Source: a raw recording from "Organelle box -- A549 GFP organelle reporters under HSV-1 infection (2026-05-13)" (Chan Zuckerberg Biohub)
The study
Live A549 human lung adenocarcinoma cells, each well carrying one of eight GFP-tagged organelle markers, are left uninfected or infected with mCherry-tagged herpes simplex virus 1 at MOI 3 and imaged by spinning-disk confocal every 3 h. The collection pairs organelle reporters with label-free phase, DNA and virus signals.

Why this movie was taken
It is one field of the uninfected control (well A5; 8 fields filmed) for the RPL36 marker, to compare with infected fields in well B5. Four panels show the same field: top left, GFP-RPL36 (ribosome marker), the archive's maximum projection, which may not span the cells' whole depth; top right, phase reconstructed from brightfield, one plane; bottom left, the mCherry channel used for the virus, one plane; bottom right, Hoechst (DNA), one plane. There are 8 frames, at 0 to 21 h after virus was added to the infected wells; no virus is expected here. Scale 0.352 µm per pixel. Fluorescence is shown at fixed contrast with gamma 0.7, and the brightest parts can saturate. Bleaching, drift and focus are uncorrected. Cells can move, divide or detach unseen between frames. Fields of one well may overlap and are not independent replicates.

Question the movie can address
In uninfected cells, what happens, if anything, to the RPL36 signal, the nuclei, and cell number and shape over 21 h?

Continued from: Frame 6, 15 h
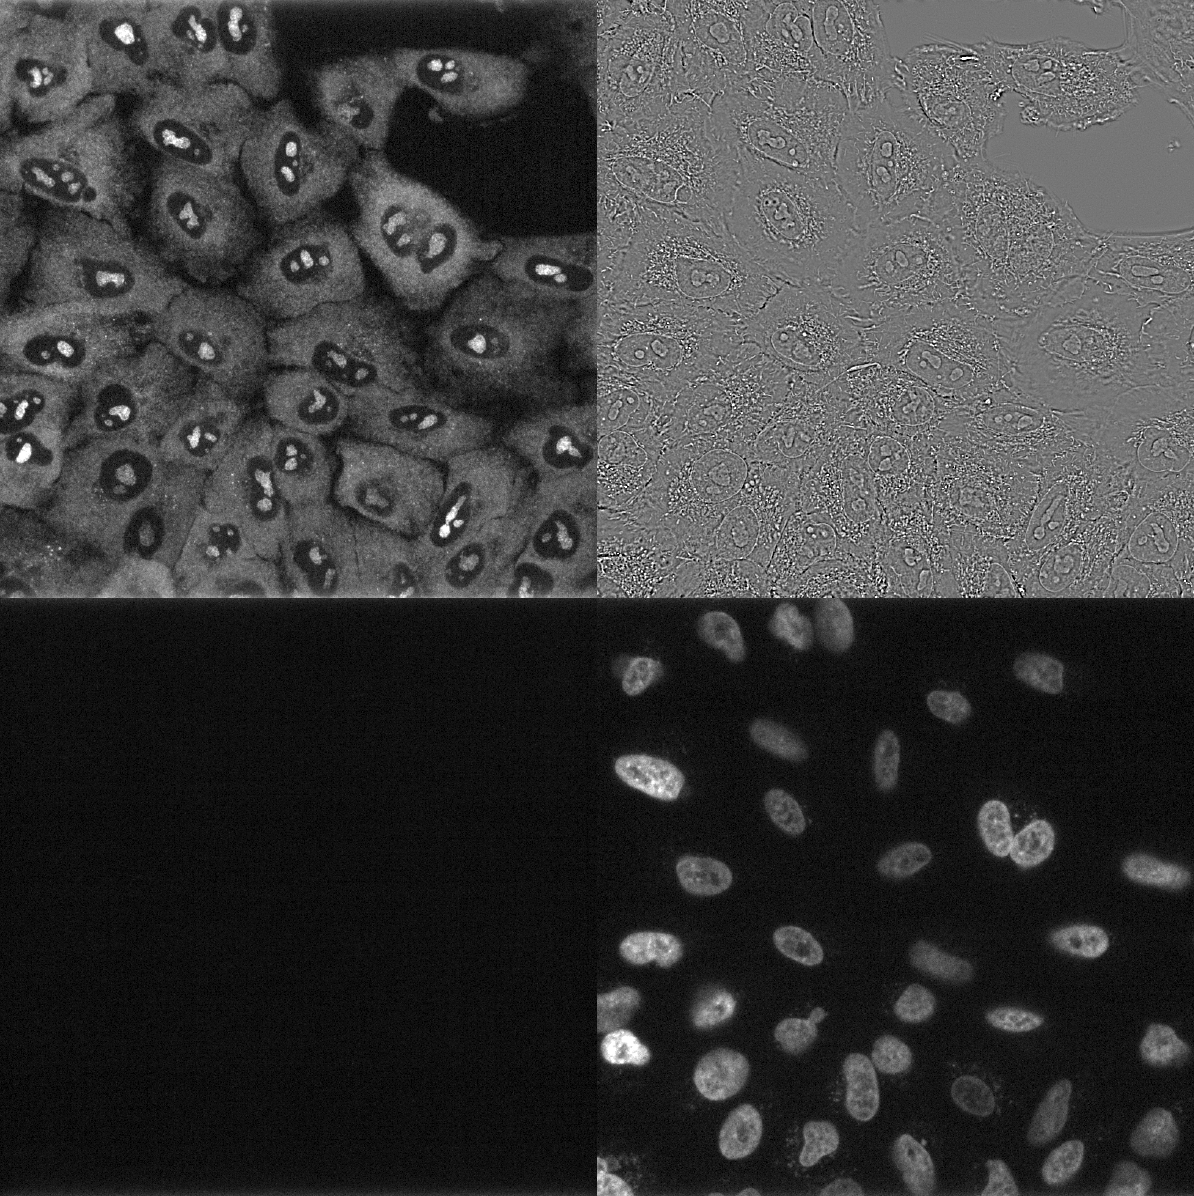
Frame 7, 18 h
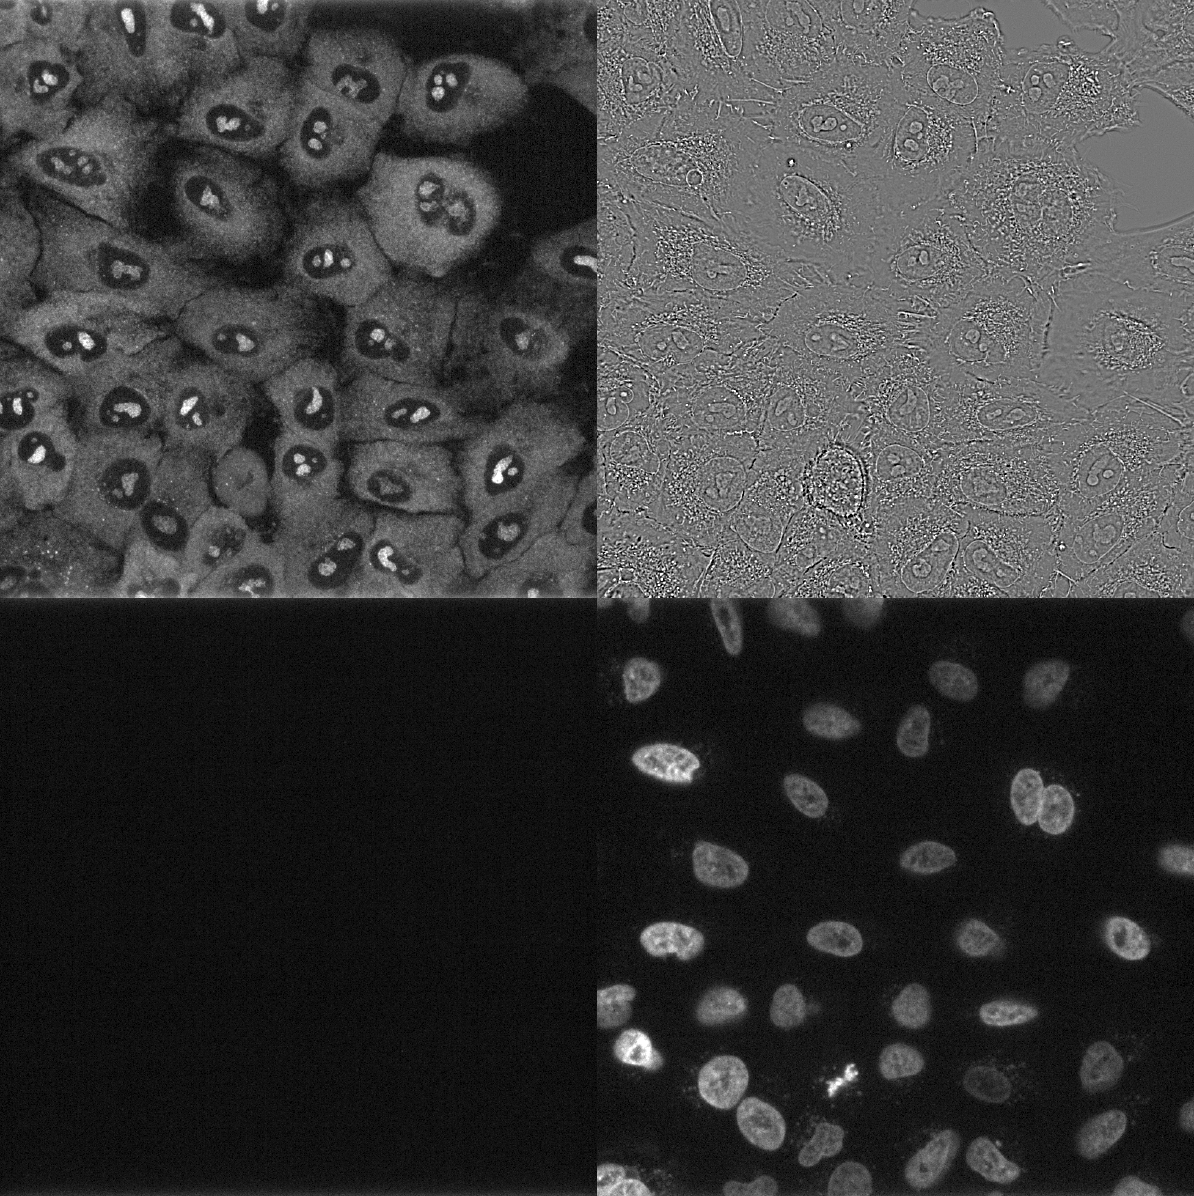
A lower-island cell has entered mitosis, so this uninfected population is still cycling at 18 h. Its chromosomes form a bright, jagged Hoechst bar, fitting late prometaphase or early metaphase; its body has rounded, and RPL36 is diffuse without nucleoli. It is probably the cell that had an elongated nucleus with nucleoli at 15 h, in which case envelope breakdown, nucleolar disassembly and rounding all fell within this interval.

Nearby, the necked bud has become faint and may have retracted or left the Hoechst plane. Its sister nucleus, just below the mitotic cell, is still bent and constricted, as it has been since 12 h; what is new is weaker contrast between its nucleoplasm and the cytoplasm, with dimmer nucleoli. It does not look condensed, so overlap with cytoplasm in the projection is as likely as a real change in RPL36.

The formerly creased nucleus keeps its nucleoli but now has a notch where the round phase body sits. That body has stayed at this end of the nucleus since 3 h and excludes both RPL36 and Hoechst, so it is probably a long-lived vacuole now indenting the envelope. The binucleate cell persists, migrating cells have narrowed the open space, and the virus channel stays dark.

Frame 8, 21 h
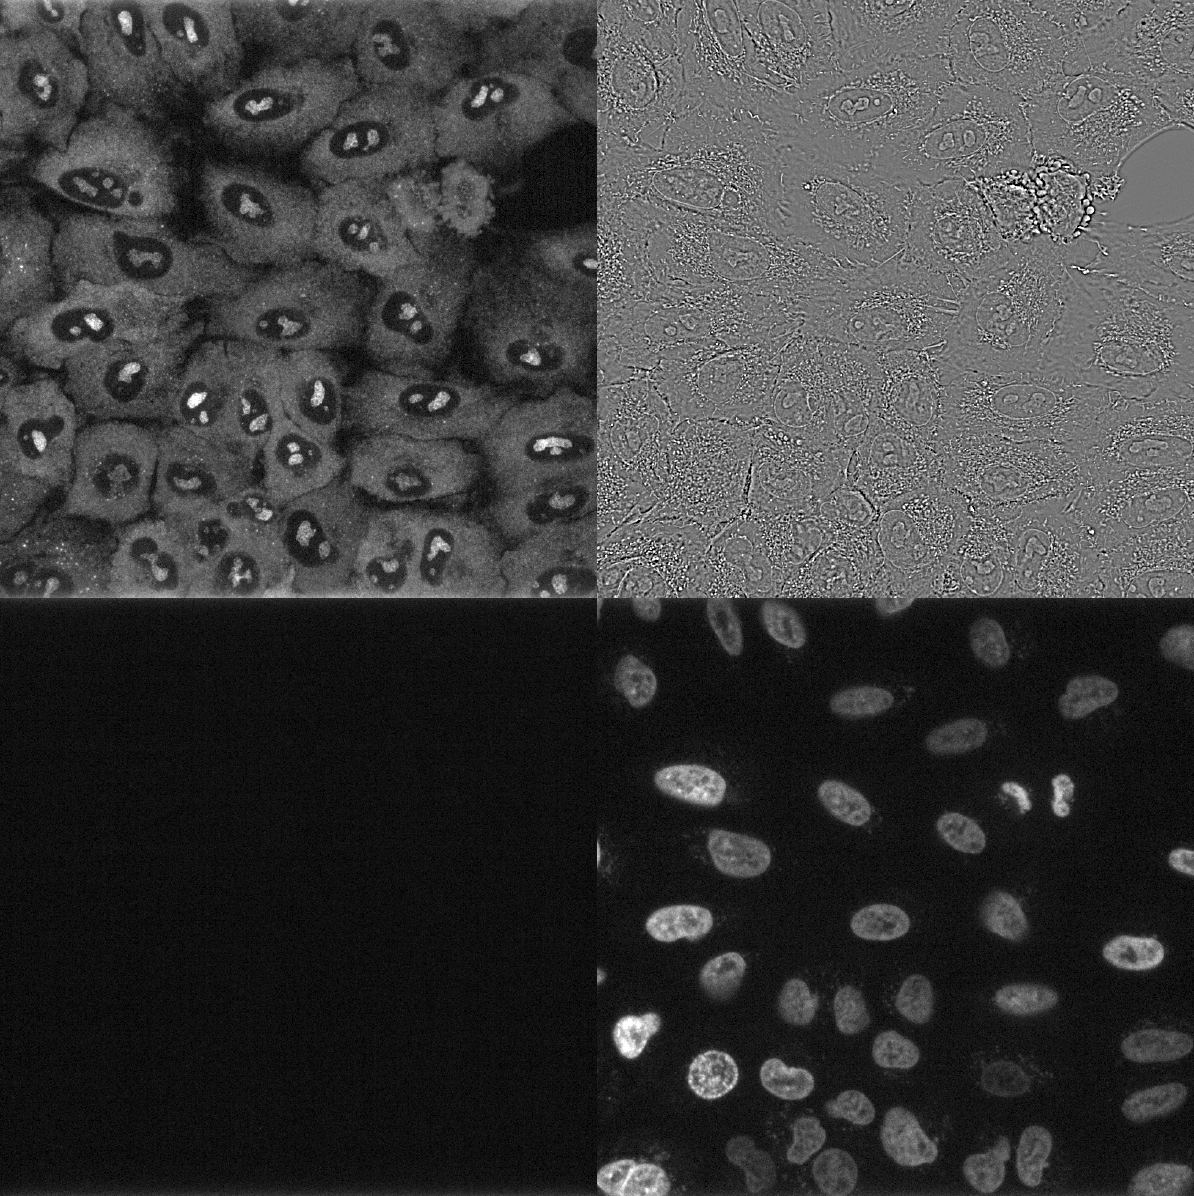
The probable binucleate cell appears to have entered mitosis and to be at late anaphase or telophase. Its two broad nuclei have become two narrow, condensed Hoechst plates facing each other, in adjoining bodies with diffuse RPL36 and no nucleoli. In other cancer lines most binucleate cells do enter mitosis, with spindles that may be bipolar or multipolar [PMC3208627]. One plate here is pinched into two lobes, so an abnormal spindle is possible. Vigorous surface blebbing could reflect actomyosin contraction during cytokinesis, but death cannot be excluded without a later frame.

The metaphase cell seen at 18 h has finished: two small extra nuclei with clustered RPL36 and matching Hoechst signal flank its former site and are its probable daughters. To its left, a neighbour is probably in prophase, its nucleus smaller and round with coarse Hoechst granules, its nucleoli dimmer and its RPL36 exclusion weaker.

The nucleus notched by the vacuole has smoothed. The constricted one has regained clear RPL36 exclusion but is still bent and its nucleoli are smaller, so only its loss of contrast was reversible. Elsewhere RPL36 remains nucleolar and cytoplasmic, the sheet has nearly closed, and the virus channel stays dark. Over 21 h, the main RPL36 changes here followed the cell cycle.

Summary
Uninfected A549 cells kept making ribosomes, dividing and migrating for 21 h. RPL36 marks nucleoli, where large subunits assemble, and the cytoplasm, where ribosomes translate; the nucleoplasm between holds little. Mitosis interrupted this pattern. Cells with metaphase-like chromosome bars at 3, 6 and 18 h had diffuse RPL36 and no nucleoli, consistent with nuclear envelope breakdown and halted rRNA synthesis. The compact daughters at 12 h had no nucleoli and only partial RPL36 exclusion, but by 15 h they had bright nucleoli and clear nuclear exclusion. Other probable daughters had granular RPL36 at 6, 9 and 12 h, then fewer, larger bodies by the next frame, as expected when nucleolar fragments fuse in G1. About eight completed divisions can be inferred, three of them by 6 h. Division and entry at the edges raised visible nuclei from roughly 25 to roughly 45, while cell cover rose from about 55% to 95% of the field. At 21 h, a probable binucleate cell appeared to be dividing amid strong blebbing, and a neighbour was probably in prophase.

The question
The movie answers it largely. RPL36 stayed nucleolar and cytoplasmic in interphase from 0 to 21 h, with clear redistribution mainly in mitosis (3, 6, 18 and 21 h) and early G1 (6, 9 and 12 h). Typical cytoplasmic RPL36 brightness stayed within about 10% of its starting level. In one infected field compared on the same scale it fell by more than half, so the stability is not a blind spot of the measure. A few interphase nuclei changed shape or briefly lost contrast with the cytoplasm, and the contrast recovered (12 to 15 h; 18 to 21 h). Cell number rose and the gaps filled. Total RPL36 per cell is not settled, because cell thickness is unknown and bleaching uncorrected. Three-hour gaps and open edges leave lineages and division rate uncertain. One infected field is not enough to define the viral effect.

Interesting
1. The probable binucleate cell seems to divide. Its two nuclei stayed together through 18 h, and two condensed plates, one of them two-lobed, appeared by 21 h. Both chromosome sets may have shared one spindle, producing two mononucleate cells with extra DNA, or the spindle may have been multipolar, as in other binucleate cancer cells [PMC3208627]. Confidence is moderate for mitosis and low for spindle arrangement; death remains possible. Imaging every few minutes with tubulin, membrane and caspase reporters would test this.

2. Interphase nuclei deform, and some recover. One beside a long-lived vacuole-like body was creased at 12 h, smooth at 15 h, notched at 18 h and smooth at 21 h. A budded nucleus instead divided between 6 and 9 h, and its descendants stayed irregular. Crowding or the vacuole could deform the first; a lamina or chromosome defect could explain the second. Confidence is high for the shape changes and low for the causes and for any leakage, since projecting overlying cytoplasm could mimic it. Z-stacks with lamin and an NLS reporter would distinguish these.

3. One cell reached metaphase at 6 h while angular and attached. Persistent adhesion or incomplete cortical tension could limit rounding. Confidence is moderate, as rounding may have come later. Imaging paxillin and myosin, with altered adhesion, would test it.

